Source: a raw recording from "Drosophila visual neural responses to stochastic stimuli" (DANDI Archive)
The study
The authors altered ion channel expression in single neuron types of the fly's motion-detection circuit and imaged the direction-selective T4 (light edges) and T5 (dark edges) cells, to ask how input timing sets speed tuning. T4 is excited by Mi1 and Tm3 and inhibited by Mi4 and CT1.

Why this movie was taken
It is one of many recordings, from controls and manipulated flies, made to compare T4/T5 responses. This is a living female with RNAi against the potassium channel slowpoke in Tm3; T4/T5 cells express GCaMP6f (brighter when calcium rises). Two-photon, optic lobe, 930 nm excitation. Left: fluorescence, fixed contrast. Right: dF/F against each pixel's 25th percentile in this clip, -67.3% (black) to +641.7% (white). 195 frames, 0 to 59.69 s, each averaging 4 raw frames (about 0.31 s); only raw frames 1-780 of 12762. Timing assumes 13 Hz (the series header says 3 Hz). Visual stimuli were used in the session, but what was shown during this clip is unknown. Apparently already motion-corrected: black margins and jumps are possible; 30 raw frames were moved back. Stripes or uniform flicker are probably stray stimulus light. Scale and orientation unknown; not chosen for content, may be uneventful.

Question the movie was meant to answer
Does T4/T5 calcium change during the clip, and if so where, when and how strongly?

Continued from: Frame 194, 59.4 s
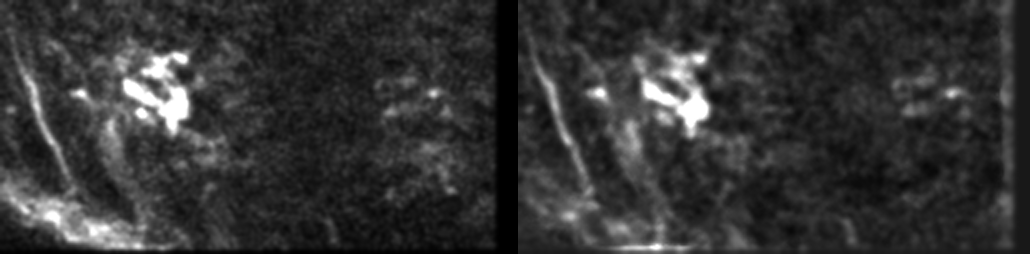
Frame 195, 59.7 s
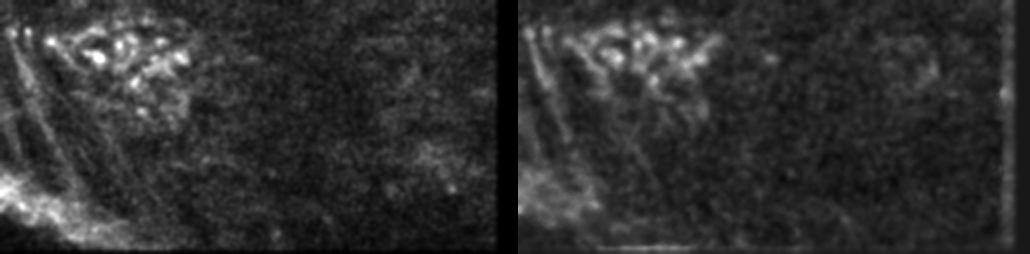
The front of T4/T5 activity has moved nearer the upper edge as the clip ends. The compact, intensely bright cluster fades within about 0.3 s and a wider, dimmer mesh of beads and loops lights up beyond it, as the edge passes from one group of receptive fields to the next. Loops around dark spaces could be interwoven terminals or labelled cytoplasm around unlabelled material.

The thick neurite of the last view dims and several thin parallel ones are active, brightest toward their upper ends. Across the field the patch is at rest, with weak activity remaining above it. The marginal neuropil stays at about three times its resting level, brightest toward its outer corner and unchanged in place, so its calcium is still high.

The landmarks match the resting view well, so there is nothing here to recover from except the response itself. The wave near 11 s needed about 1.5 s from the lower to the upper edge, and this one has run for about 1.2 s, so it is probably close to leaving the field.

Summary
T4 and T5 cells compute the direction of light and dark edges, respectively, from differently timed inputs. Slowpoke knockdown in Tm3 should alter one T4 input, but GCaMP6f reports only T4/T5 calcium. Five times in the minute, beginning near 10.5, 22.5, 34, 46 and 58.5 s, a strip of activity swept across the labelled tissue in about 1.5–2 s, lighting successive neurites, beads and terminals or arbors. Each structure brightened and faded where it lay, while the marginal neuropil, the parallel neurites and the patch across the field stayed close to their usual places. The sweeps ran one way near 11, 23 and 59 s and the other way near 35 and 47 s. A uniform background rose around the first, third and fifth and fell around the second and fourth, as stray light from a display would if light and dark edges crossed it in turn. Between sweeps the population was quiet, under either a bright or a dark background.

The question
Yes, T4/T5 calcium changes, strongly and locally. The brightest structures reach about 5–6 times above baseline in the waves with rising background and about 2–3 times in those with falling background. The marginal neuropil rises about four-, three- and threefold in the former and by a third to two fifths in the latter. Because the order of activation reverses while the anatomy stays, and four other flies, including two controls, respond at the same times, these are very probably visual responses of a retinotopic array, mostly T4 to light edges and T5 to dark edges. The stimulus itself is inferred, not recorded here. The even rise of roughly 40% in dF/F at 13–20 and 37–43 s is probably stray light, not calcium. Brain movement is small and mostly sideways, as at 14.5 s, and the blank strips near 11 and 35.5 s are realigned frames. No response involves the whole population at once. Nothing follows about Tm3 slowpoke or speed tuning, since edge speed is unknown and the flies differ in imaging plane.

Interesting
1. A curved neurite near the lower edge fires in all three light-edge waves, early in two and late in the one running the other way, and not clearly in the dark-edge waves. It is probably T4, or several close T4 neurites, given that opposite directions both drive it. Slow edges in many directions, with single-cell labelling, would test it. I am fairly sure of the pattern, less of the identity.

2. A forked process near the marginal neuropil is active in the first four waves, whatever the polarity. T4 and T5 cells of one preferred direction share a lobula plate layer, so neighbours could overlap there. Labelling T4 and T5 separately would show whether one cell does both.

3. Light-edge waves are about twice as strong as dark-edge waves here. The ratio ranges from about 1 to 2 in the four other flies, so it may depend on which layer was imaged. Many flies, with matched planes and the stimulus record, would be needed before linking it to the Tm3 knockdown.

